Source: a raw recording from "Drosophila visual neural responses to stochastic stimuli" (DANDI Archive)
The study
The authors image neurons of the motion-detection circuit in the optic lobe of living fruit flies during visual stimulation. They alter ion channel expression in single cell types to ask how the timing of inputs to the direction-selective T4 and T5 cells bears on the speed tuning of motion detection.

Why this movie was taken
It is one of many recordings collected to measure the responses of individual cell types, here in a female control fly with no manipulation listed (Mi1_GC6f). Mi1 neurons, excitatory medulla inputs to T4, carry GCaMP6f, which brightens as calcium rises. Two-photon imaging, 930 nm excitation, one fluorescence panel. The clip is an excerpt (raw frames 357-1136 of 11368), 4 raw frames averaged per frame, 195 frames, 0 to 59.69 s using the stated 13 Hz rate (the series header says 3 Hz, taken to be an error). The stimulus shown and its times are not stored; horizontal stripes or uniform flicker are probably stray stimulus light. Frames appear already motion-corrected; 46 raw frames shifted by over 8 px were moved back, so black margins and jumps can occur. Smoothing 1 px, fixed contrast, gamma 0.9, enlarged 2x. No bleaching correction was added. Scale not recorded; the picture may be rotated or mirrored. The clip was not chosen for its content and may be uneventful.

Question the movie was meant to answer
How does calcium in Mi1 neurons of a control fly vary over time during a visual stimulus session?

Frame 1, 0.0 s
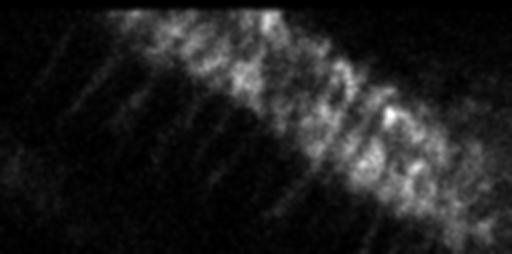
Mi1 neurons are columnar cells of the fly medulla, roughly one per visual column, so the array forms a retinotopic map. In other work each takes its main lamina input, from L1, on arbors in layers M1 and M5 and has its output in M9–M10, where it provides cholinergic input to T4 (PMC6845231, PMC5435463, PMC8891015). L1 is glutamatergic and hyperpolarizes to light, so this synapse inverts sign: brightening relieves Mi1 of inhibition, Mi1 depolarizes and calcium enters (PMC6845231). GCaMP6f reports that calcium with sensor kinetics that blur the fastest changes. This control recording gives a baseline for judging whether altered channel expression shifts the timing of input to T4.

Here the Mi1 arbors pack into one dense layer, with clumps that probably belong to neighbouring columns. Thin, roughly parallel neurites leave one face, as expected of axon shafts. The layer is only about three shaft spacings deep, and a faint second band lies about five spacings beyond it along the shafts. Those proportions suggest M9–M10 terminals, with M5 as the distant band, though M1–M5 is not excluded. GCaMP6f is strongest in a few varicosities, but one frame cannot separate calcium from expression, density or focus.

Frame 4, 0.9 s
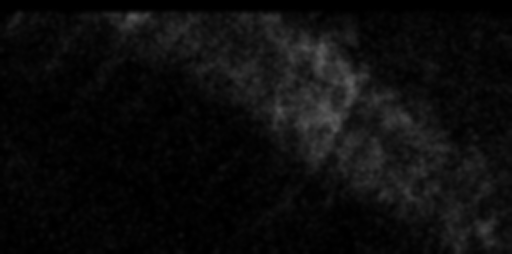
Mi1 neurons across the layer are probably returning from a high-calcium state, and the columns do not fall together. By 0.3 s GCaMP6f has already dropped sharply in several of the brightest varicosities, while a neighbouring group of columns mid-layer holds or slightly gains signal. That group fades by 0.6 s, and by 0.9 s the whole layer is dim, with this patch still the most visible. So much of the initial brightness was probably calcium above rest rather than expression alone.

A likely cause is loss of ON drive: as local light falls, Mi1 repolarizes, calcium channels close, and pumps and exchangers clear calcium from the terminals. The staggered decline would fit retinotopic columns seeing different light histories. A decay over several hundred milliseconds also includes GCaMP6f's own off-rate, so membrane voltage probably fell sooner. Fine structure blurs and the shafts fade too, so a focus shift may contribute, although the mid-layer lag argues against uniform dimming.

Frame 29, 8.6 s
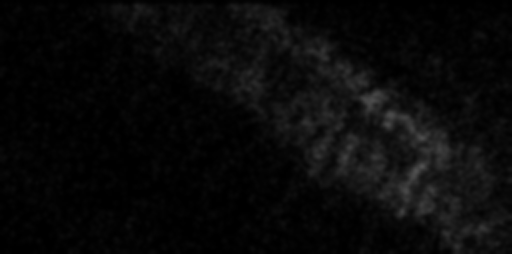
Mi1 neurons settle into a low-calcium state and then a local group of columns becomes active again. GCaMP6f is dim along the whole layer at 2.2–3.4 s, rises faintly by 4.9 s, and by 6.2 s brightens most in neighbouring arbors beyond the mid-layer group that faded last. Both faces of the layer light up there, joined by short strands, as if the same columns were filling with calcium in two tiers. By 7.4 s the inner-face arbors have dimmed, while an outer-face clump nearer mid-layer holds; most are weaker by 8.6 s.

The likely cause is local brightening, which would lower L1's glutamate release and free these columns from inhibition. Without stimulus times, spontaneous activity remains possible, and the rise over about 2 s is slower than the sensor requires.

The tissue stays nearly in place through the first decline, so most of that loss was probably calcium rather than movement. Two tiers could be M9 and M10, or M1 and M5; the dense strands between them and their closeness favour M9–M10, since M1 and M5 should lie further apart.

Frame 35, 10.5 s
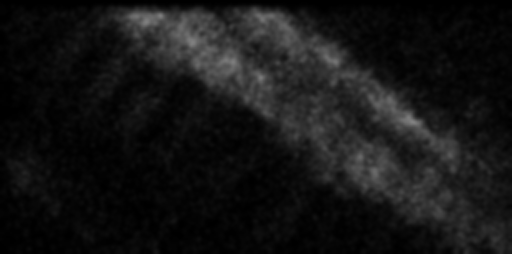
Mi1 neurons keep a weak residue of the 6.2 s episode until about 9.8 s, then calcium rises fast, led by columns at the opposite end of the imaged layer. Those columns, which contributed little at 6.2 s, roughly double their GCaMP6f signal by 10.2 s, while mid-layer gains about a quarter and the 6.2 s group less than a tenth. By 10.5 s both tiers at the leading end are about five times brighter than a second earlier, and the far columns less than half again as bright.

If this is calcium, the leading columns have been released from L1's inhibition within a few hundred milliseconds, probably because light rose first in their part of the visual field. T4 there would then receive acetylcholine before T4 elsewhere on the map.

Movement is an alternative for part of this: the short strands between tiers blur at 10.5 s just as faint shafts and a distant patch appear, which could mean a different plane or smear within the averaged frame. Such smear would not easily produce a graded gain along the layer that had already begun at 10.2 s.

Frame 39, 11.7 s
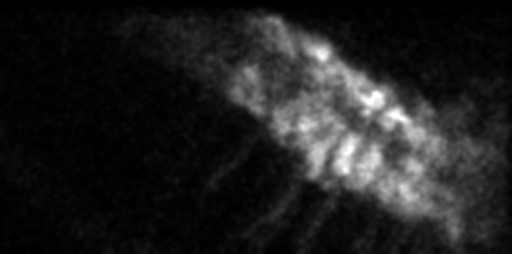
Mi1 columns hold a strong calcium signal, and it narrows and shifts along the map. Once fine structure returns at 10.8 s, GCaMP6f is brighter, not dimmer, which favours a real calcium rise over movement alone. Columns at one end then fade from 11.1 s and are nearly dark by 11.7 s, while those from mid-layer toward the other end brighten in both tiers. The last inner-tier arbors toward that far end gain only by 11.7 s.

Local ON drive is probably ending in some columns as it begins in their neighbours, as when a bright region passes over the visual field. T4 would then receive acetylcholine in sequence across columns. A tilting focal plane could mimic part of this, since tissue still shifts at 11.1 and 11.7 s.

Shafts fade below the dimming columns and stay visible below the active ones, so their visibility partly reports calcium and was weaker evidence of a focus change than I suggested.

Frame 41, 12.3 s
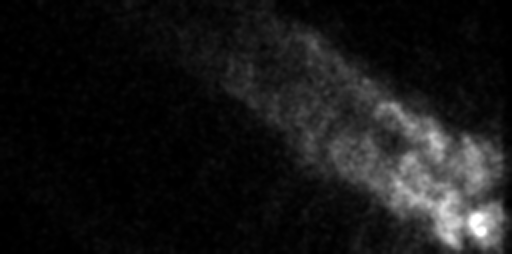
Mi1 columns continue to hand activity along the map, and the strongest calcium signal reaches the far end of the imaged layer. At 12.0 s the mid-layer columns have already begun to fade while both tiers of the far-end columns brighten. By 12.3 s mid-layer is dim, the far-end arbors have passed their peak, and GCaMP6f is strongest in a clump at the very end that was barely visible at 11.7 s.

Fine strands between tiers are sharp at 12.0 s, so this simultaneous loss and gain is hard to explain by blur and strengthens the case for a travelling calcium signal. Probably a bright region or bar is crossing the visual field, driving each column through L1 and then releasing it. Shafts follow too, visible mainly below the far-end columns at 12.0 s.

Blur returns at 12.3 s, so movement may exaggerate the last decline, and GCaMP6f's off-rate makes the trailing side lag the voltage.

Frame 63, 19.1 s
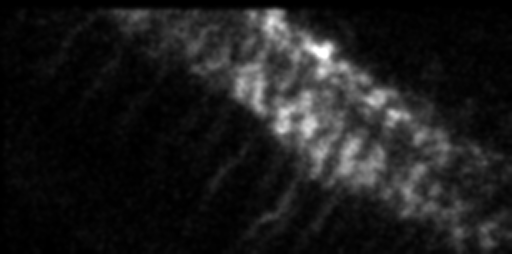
Mi1 neurons finish the travelling response, rest for several seconds, and then start a second wave from the same end of the map. The far-end columns, brightest at 12.3 s, have fallen to baseline by 13.5 s, and the whole layer stays dim through 16.9 s, so the response does not persist once its drive is gone. A faint rise by 17.8 s is clearest in both tiers of columns just beyond mid-layer. Between 18.2 and 18.5 s calcium climbs about fourfold in the columns at the end that led last time, and they peak at 18.5–18.8 s. By 19.1 s they are already fading while mid-layer arbors and outer-face clumps are brightest and the far end is still weak.

Varicosities and shafts are sharp from 18.5 to 19.1 s, so this is an ordered calcium rise rather than blur. Light probably rose first over the leading columns and then moved on, lifting L1's inhibition from one column after another, with calcium also rising in their axon shafts. The small early gain beyond mid-layer stands apart from the sweep and needs another cause.

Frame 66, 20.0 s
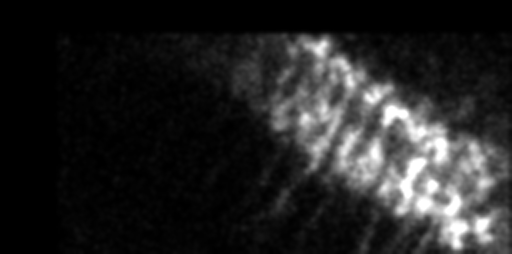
Mi1 neurons carry the second wave on along the map in the same direction as the one at 11–12 s. Columns at the near end keep fading at 19.4 s and are almost dark by 19.7 s, while far-end columns climb in both tiers to their strongest GCaMP6f signal of this interval at 20.0 s. Mid-layer columns between them remain active.

The same outer arch and elongated inner arbor can be followed from 19.4 to 20.0 s as they brighten, so calcium is rising within identifiable neurites. Blur at 19.7 s and a large shift of the stored image at 20.0 s could still distort the amplitudes.

Shafts follow the wave, disappearing below silent columns and appearing below the far end. A repeat about 8 s later, with similar order and pace, each front taking about 1.5 s to cross the imaged map, suggests a moving bright stimulus lifting L1's inhibition column by column rather than spontaneous activity. It would again give T4 sequential acetylcholine input.

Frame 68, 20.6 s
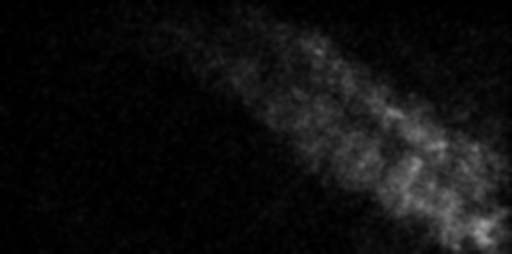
Mi1 neurons are now recovering from the second wave, and calcium falls last where the wave arrived last. At 20.3 s the layer is still sharp, and the same outer arch and elongated inner arbor have dimmed since 20.0 s, so this first drop is unlikely to be blur. Mid-layer columns lose nearly half their signal, while the terminal clump at the far end stays bright even as its immediate neighbour fades. By 20.6 s the whole layer is dim, with a residue in both tiers strongest toward that end.

Probably the bright region has moved past these columns' receptive fields, so L1 depolarizes and its glutamatergic inhibition of Mi1 returns, calcium channels close, and calcium is cleared. Halving within about 0.3 s is probably shaped partly by GCaMP6f's off-rate, so voltage, and probably acetylcholine release onto T4, may have fallen faster.

The tissue shifts and fine structure smears at 20.6 s, so the final drop and the vanishing shafts probably overstate the calcium decline.

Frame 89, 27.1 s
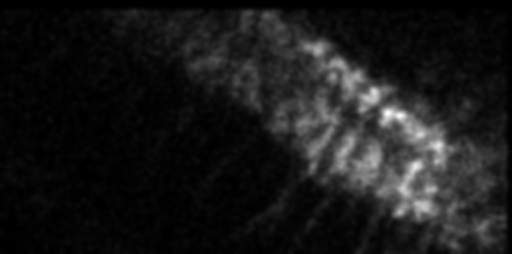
Mi1 neurons return to rest and then refill with calcium for a third time, starting in one group of columns before much of the map joins in. The residue of the second wave is gone by 21.5 s, so that decline was largely real, and the layer stays quiet through 24.0 s. By 24.9 s GCaMP6f rises faintly in both tiers of columns between mid-layer and the far end, the same group that brightened alone at 6.2 s. These same slanting inner neurites and outer clumps strengthen at 25.8 s and are bright at 27.1 s, when mid-layer columns and shafts have joined and both ends lag.

Because identifiable neurites brighten in place, calcium explains this better than refocusing. A rise over about 3 s is too slow for GCaMP6f kinetics alone, so relief from L1's inhibition probably builds gradually.

The 8 s recurrence again favours a stimulus, but this early focus beyond mid-layer, also faintly present at 17.8 s, means a simple bar crossing from the near end does not explain the onset well.

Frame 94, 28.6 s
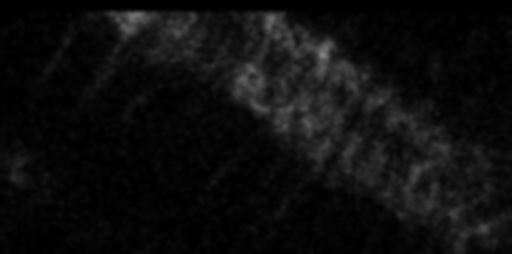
Mi1 neurons fill almost the whole map nearly together and then empty from the far end toward the near end. Far-end columns rise at 27.4 s, and by 27.7 s both tiers carry calcium along almost the whole layer, with every group peaking at 27.7–28.0 s. At 28.0 s the outer arch and elongated inner arbor dim in place while inner arbors on the near side of mid-layer hold or still gain. These fade in turn, and by 28.6 s a near-end clump whose shafts remain visible stands out. Fine structure persists, so blur explains little of this.

The order of the fall is the reverse of the first two waves, but it crosses the map in about 0.5 s rather than 1.5 s. That fits a stimulus moving in another direction, perhaps largely across the imaged row of columns, with L1's inhibition returning nearly everywhere at once.

A faint distant patch brightens with the near-end columns and their shafts. It is probably the M5 arbors of the same cells, since two closely spaced tiers with no shafts beyond them fit M9–M10, the proximal end of Mi1.

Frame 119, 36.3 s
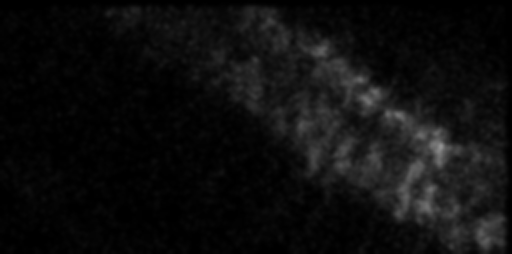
Mi1 neurons empty of calcium after the third response, then refill slowly, beginning again in columns from mid-layer toward the far end. The layer is near its dimmest at 29.8–31.1 s. By 32.6 s GCaMP6f has risen faintly in both tiers there and changes little by 33.8 s, then the outer-tier clumps strengthen at 35.1 s. At 36.3 s these clumps and the elongated inner arbor are clearly brighter in place, while the near end lags.

This climb of about 4 s is far slower than the sensor or the earlier sweeps. Calcium may first recover from a post-stimulus trough as inhibition or adaptation upstream of Mi1 wears off, with a local rise in light adding the later gain. In other work the GABAergic feedback neuron C2 restrains Mi1 responses (PMC13211874). The same columns also led at 6.2 s and 24.9 s, so a slow stimulus or a brighter background in their part of the field remains possible, and the movie cannot choose between these.

The distant patch has faded along with the near-end columns and shafts, as expected if it belongs to the same cells.

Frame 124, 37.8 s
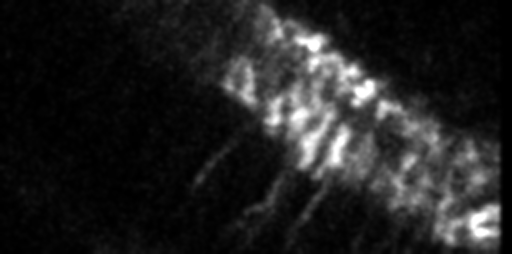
Mi1 neurons switch from the slow refill to a fast response that moves toward the near end while a second one starts behind it. From 36.6 to 36.9 s the outer arch and elongated inner arbor, between mid-layer and the far end, gain calcium first, and thin shafts appear below them. Mid-layer arbors climb from 37.2 s and, by 37.8 s, outshine that first group, which has dimmed in place; a ring-like inner arbor toward the near end has also filled. The terminal far-end clump climbs steadily over the same second, although its neighbours toward mid-layer are fading.

This faster rise supports new ON drive added to the slow refill. Brightening probably relieves L1's inhibition in two separated parts of the map while it returns between them, as with a patterned or two-edged stimulus, so a single moving bar is too simple. Sharper focus at 37.8 s may exaggerate the peak, but not the simultaneous dimming of the first group. Shafts now extend below mid-layer, consistent with calcium in the axons bound for T4.

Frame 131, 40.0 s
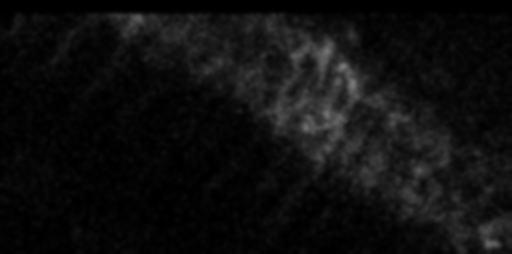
Mi1 columns carry two waves of calcium in the same direction, from the far end toward the near end, before the whole map falls quiet. From 38.2 to 38.8 s one wave leaves the elongated mid-layer arbors for columns nearer the near end, and their shafts become visible in turn. Meanwhile the second leaves the terminal clump and fills both tiers of the columns toward mid-layer, with a dim gap between the two.

A drifting pattern with more than one bright stripe, such as a grating, probably modulates L1's inhibition of Mi1 periodically, so T4 would receive repeated sequences of input.

By 39.4 s the far end has dimmed and the strongest GCaMP6f signal lies around mid-layer, where it fades in place by 40.0 s, suggesting the drive stopped rather than moved on. Tissue displacement at 39.4 s makes exact columns hard to match, and softer focus may exaggerate the final loss. The distant patch brightens and fades with the near-end columns, supporting its identity as another arbor of the same cells, probably M5.

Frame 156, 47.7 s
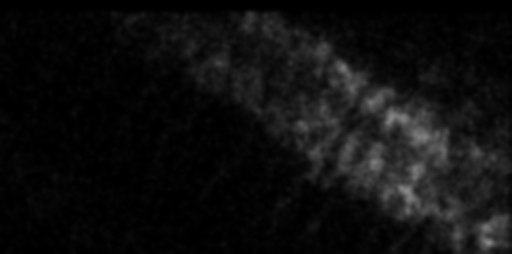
Mi1 neurons empty of calcium after the paired waves, then refill slowly without launching a new wave. GCaMP6f is near its floor along the map at 41.2–42.5 s. It rises faintly by 43.7 s, and by 45.2 s the terminal clump at the far end is brightest. By 46.5 s evenly spaced inner neurites, probably one per column, and the outer clumps opposite them have strengthened in place, while the near end stays dim. Columns between mid-layer and the far end gain about another third by 47.7 s, whereas the terminal clump has slipped below its 45.2 s level.

A climb still under way after 4 s, starting again in the same part of the map about 4 s after the last response, suggests a repeatable process in these cells or their inputs, perhaps inhibition or adaptation wearing off. The repeated bias toward the far end may instead mean that those columns view a steadily lit part of the screen, although expression or focal depth could contribute.

Calcium signal concentrates in two closely spaced tiers with a dimmer gap, which fits M9 and M10 better than M1 and M5. Shafts remain faint.

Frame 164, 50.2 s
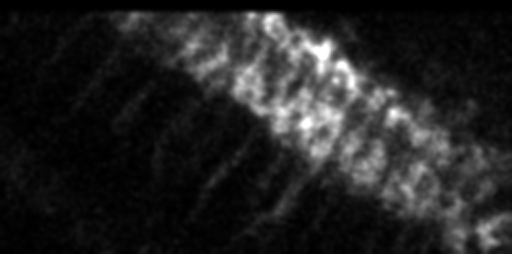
Mi1 neurons leave their plateau and fire a fast, map-wide calcium response that then begins to narrow onto mid-layer columns. Calcium changes little until 48.6 s, then edges up around mid-layer and the near end by 49.2 s, when shafts emerge faintly. By 49.8 s both tiers are bright along the whole layer, including the near-end columns that stayed dim during the slow refill. By 50.2 s near-end arbors and the neighbours of the terminal clump have dimmed, while outer clumps, the ring-shaped arbor and inner arbors of mid-layer gain further in place.

This abrupt onset supports ON drive separate from slow recovery, probably broad brightening through L1 followed by a bright stripe over mid-layer's receptive fields. Sharp neurites and opposite changes in neighbouring columns make refocusing a poor explanation. The direction of any sweep is not yet clear.

Shafts fill with the arbors, consistent with calcium reaching axons bound for T4. About 13 s separates this onset from the last, so the roughly 8 s recurrence I used as evidence for a stimulus is not fixed.

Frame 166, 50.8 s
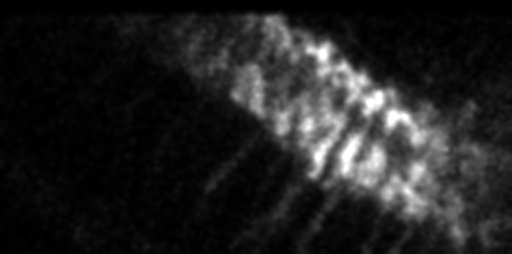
Mi1 neurons now carry calcium from near-end and mid-layer columns toward the far end, settling the direction left open at 50.2 s: it matches the first two waves and opposes the pair at 38–39 s. By 50.5 s the near end is fading and the elongated inner arbor has brightened. By 50.8 s the near end is almost dark, while this arbor and the outer arch beyond it are at their brightest of this interval.

Inner arbors closer to the far end dim by 50.5 s, then brighten by 50.8 s, as the terminal clump steadily fades. A dark phase between two bright stripes probably crosses these columns, with one stripe leaving the map as the next arrives. This strengthens the drifting-grating interpretation, with each Mi1 column freed from L1's inhibition in turn and T4 receiving ordered acetylcholine input.

Near-end shafts vanish as new ones appear under the far-side columns. Tissue shift may alter amplitudes, but it poorly explains this ordered sequence.

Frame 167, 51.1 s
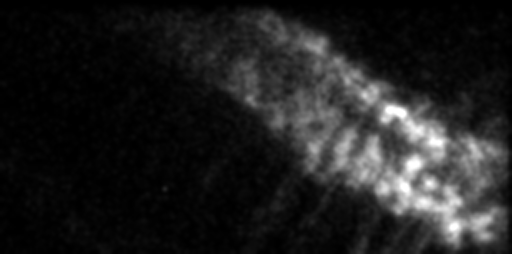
Mi1 columns pass the wave to the far end, where the terminal clump refills with calcium after fading through 50.8 s. Inner arbors between the elongated arbor and that clump brighten in both tiers, while the elongated arbor and mid-layer outer clumps lose signal. The outer arch stays bright, so calcium falls on the trailing side while it rises ahead, which a uniform focus change would not produce. Shafts follow, fading below mid-layer and showing below the far-side columns.

The clump's fall and second rise within about 1.3 s fits a bright phase, a dark phase and then another bright phase crossing its receptive fields, as the drifting-grating idea predicts. L1's inhibition is probably lifted again from these columns as it returns to those behind, so T4 would receive a second pulse of acetylcholine there. No new stripe has appeared at the near end, however, so continued periodic drive is not yet shown; the first bright phase could instead have been the broad onset response at 49.8 s.

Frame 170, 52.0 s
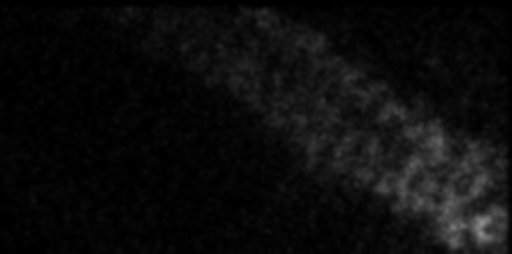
Mi1 neurons complete this wave at the far end and then lose calcium across the whole map, with no new stripe entering behind it. At 51.4 s the terminal clump and the outer neurites just before it reach their strongest GCaMP6f signal of this sweep, with sharp shafts below them, while mid-layer and the outer arch dim. By 51.7 s even these just-filled columns have dropped steeply. By 52.0 s only a weak residue remains, strongest in the terminal clump, which filled last.

As the light falls, L1 probably resumes its inhibition of Mi1, calcium channels close and pumps clear calcium, with GCaMP6f's off-rate setting much of the visible decay. Because the near end stays dark, the stimulus probably stopped after about 2 s, although a long dark phase would look similar. Drifting stripes still fit, but sustained periodic drive remains unproven.

The layer is displaced at 51.7 s, so that frame alone is weak evidence, but at 52.0 s the terminal clump is resolved back in place and much dimmer than at 51.4 s, so the fall is largely real.

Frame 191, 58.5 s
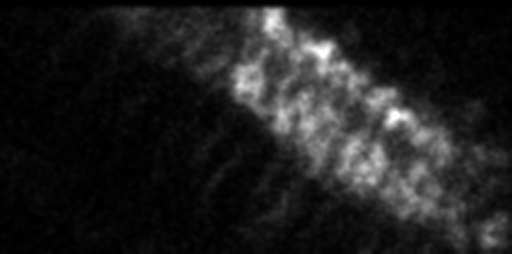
Mi1 neurons empty of calcium after the wave, rest for several seconds, and then start another wave from the near end. The residue at the far end is nearly gone by 52.9 s and no new stripe appears at 54.2–56.3 s, so the stimulus probably did stop at about 52 s. A faint gain by 57.2 s, clearest in the outer arch between mid-layer and the far end, begins like the earlier slow refills. From 57.5 s calcium instead climbs about fourfold within 0.3 s in near-end columns, with their shafts, and they peak at 57.8 s.

By 58.5 s those columns have faded, and GCaMP6f is bright in both tiers from the ring-shaped arbor through the columns beyond the arch. A darker gap precedes the moderately bright terminal clump, which the front may not yet have reached. Light probably moves from the near-end receptive fields toward the far end, lifting L1's inhibition in that order. Thin shafts below the active block suggest calcium is also rising in axons bound for T4.

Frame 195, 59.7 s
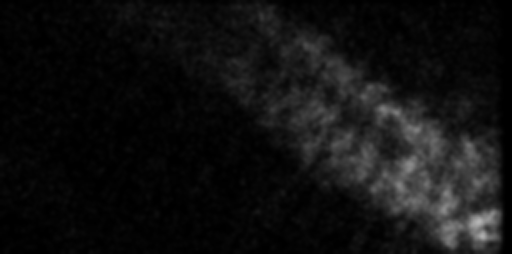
Mi1 columns pass calcium on to the far end, completing a sweep that began at the near end, and then the whole map begins to empty. The ring-shaped arbor dims by 58.8 s while mid-layer outer clumps still gain. By 59.1 s the elongated inner arbor and far-end columns are bright in both tiers, with sharp shafts below them. By 59.4 s near-side and mid-layer columns have faded in place while the terminal clump stays strong, and at 59.7 s it holds the brightest residue.

L1's inhibition probably returns in that order as the light moves on, so T4 would receive acetylcholine in sequence again. The gap at 58.5 s filled without the terminal clump dimming, so one broad bright region is enough to explain this pass.

No second stripe enters behind, as at 52 s. GCaMP6f's off-rate shapes the final decay, and blur at 59.7 s probably exaggerates it.

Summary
Mi1 neurons form a retinotopic array. In other work L1, their main lamina input, is glutamatergic and hyperpolarizes to light, so brightening relieves Mi1 of inhibition (PMC6845231, PMC6079023); Mi1 then excites T4 with acetylcholine. Here their arbors, probably the M9–M10 terminals, carried calcium signals in two close tiers, with axon shafts leaving one face. GCaMP6f fell at 0.0–0.9 s in a column pattern closely matching 39.1–40.0 s, so the clip probably opens at the end of a similar response. A local group brightened at 6.2 s, and six stronger episodes followed. Calcium travelled from the near end to the far end at 10.2–12.6, 18.2–20.6, 49.2–52.0 and 57.5–59.7 s, crossing the imaged map in about 1.5 s. At 27.4–28.6 s most columns filled together and emptied from far to near within about 0.5 s. At 36.6–40.0 s two parallel waves ran from far to near. Between most episodes calcium first sat near its floor, then climbed slowly, most toward the far end. A moving bright pattern shown in different directions probably drove the waves; the cause of the slow climbs is open.

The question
The movie answers this partly. Mi1 calcium is low between episodes, rises within a few hundred milliseconds at wave fronts, passes column by column along the map and falls by half in about 0.3 s. At 12.3 s the far end is active and the near end dark; at 28.6 s near-end columns and their shafts still stand out; at 50.2 s most columns are active; at 59.7 s activity again ends at the far end. Opposite changes in identifiable neurites at 28.0 and 50.2–50.8 s argue best against movement. Without stimulus times, latency, direction and speed tuning cannot be measured. Sensor kinetics, motion and the absence of a channel-manipulated fly leave T4 timing untested.

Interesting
1. Slow climbs start about 3.5–5 s after each response, and the same columns between mid-layer and the far end usually lead (from about 5, 17, 24, 32, 44 and 57 s); short gaps allow only a faint one. This could be recovery from inhibition or adaptation, or a slow or steady light source in that part of the field. I am fairly sure of the timing, unsure of its cause. Test with logged stimuli, uniform backgrounds, receptive-field mapping and voltage imaging.

2. Axon shafts brighten and fade with their columns, and a distant patch follows the near-end columns in every episode. It lies about five shaft spacings away, while the two tiers are less than two apart, so the patch is probably M5 and the main layer M9–M10. Calcium could then be compared between input arbors and output sites. I am sure of the coupling, moderately sure of the layers. Test with a layer marker, volumetric imaging and single-cell labelling.

3. The largest shifts of the stored image, all in one direction, come as near-to-far waves reach the far end (12.0, 20.0–20.3, 51.4, 59.1–59.4 s). Motion correction may be following the moving signal rather than the tissue; stimulus-evoked behaviour is the alternative. Confidence is moderate. Test by registering on a calcium-independent red marker while filming the fly.

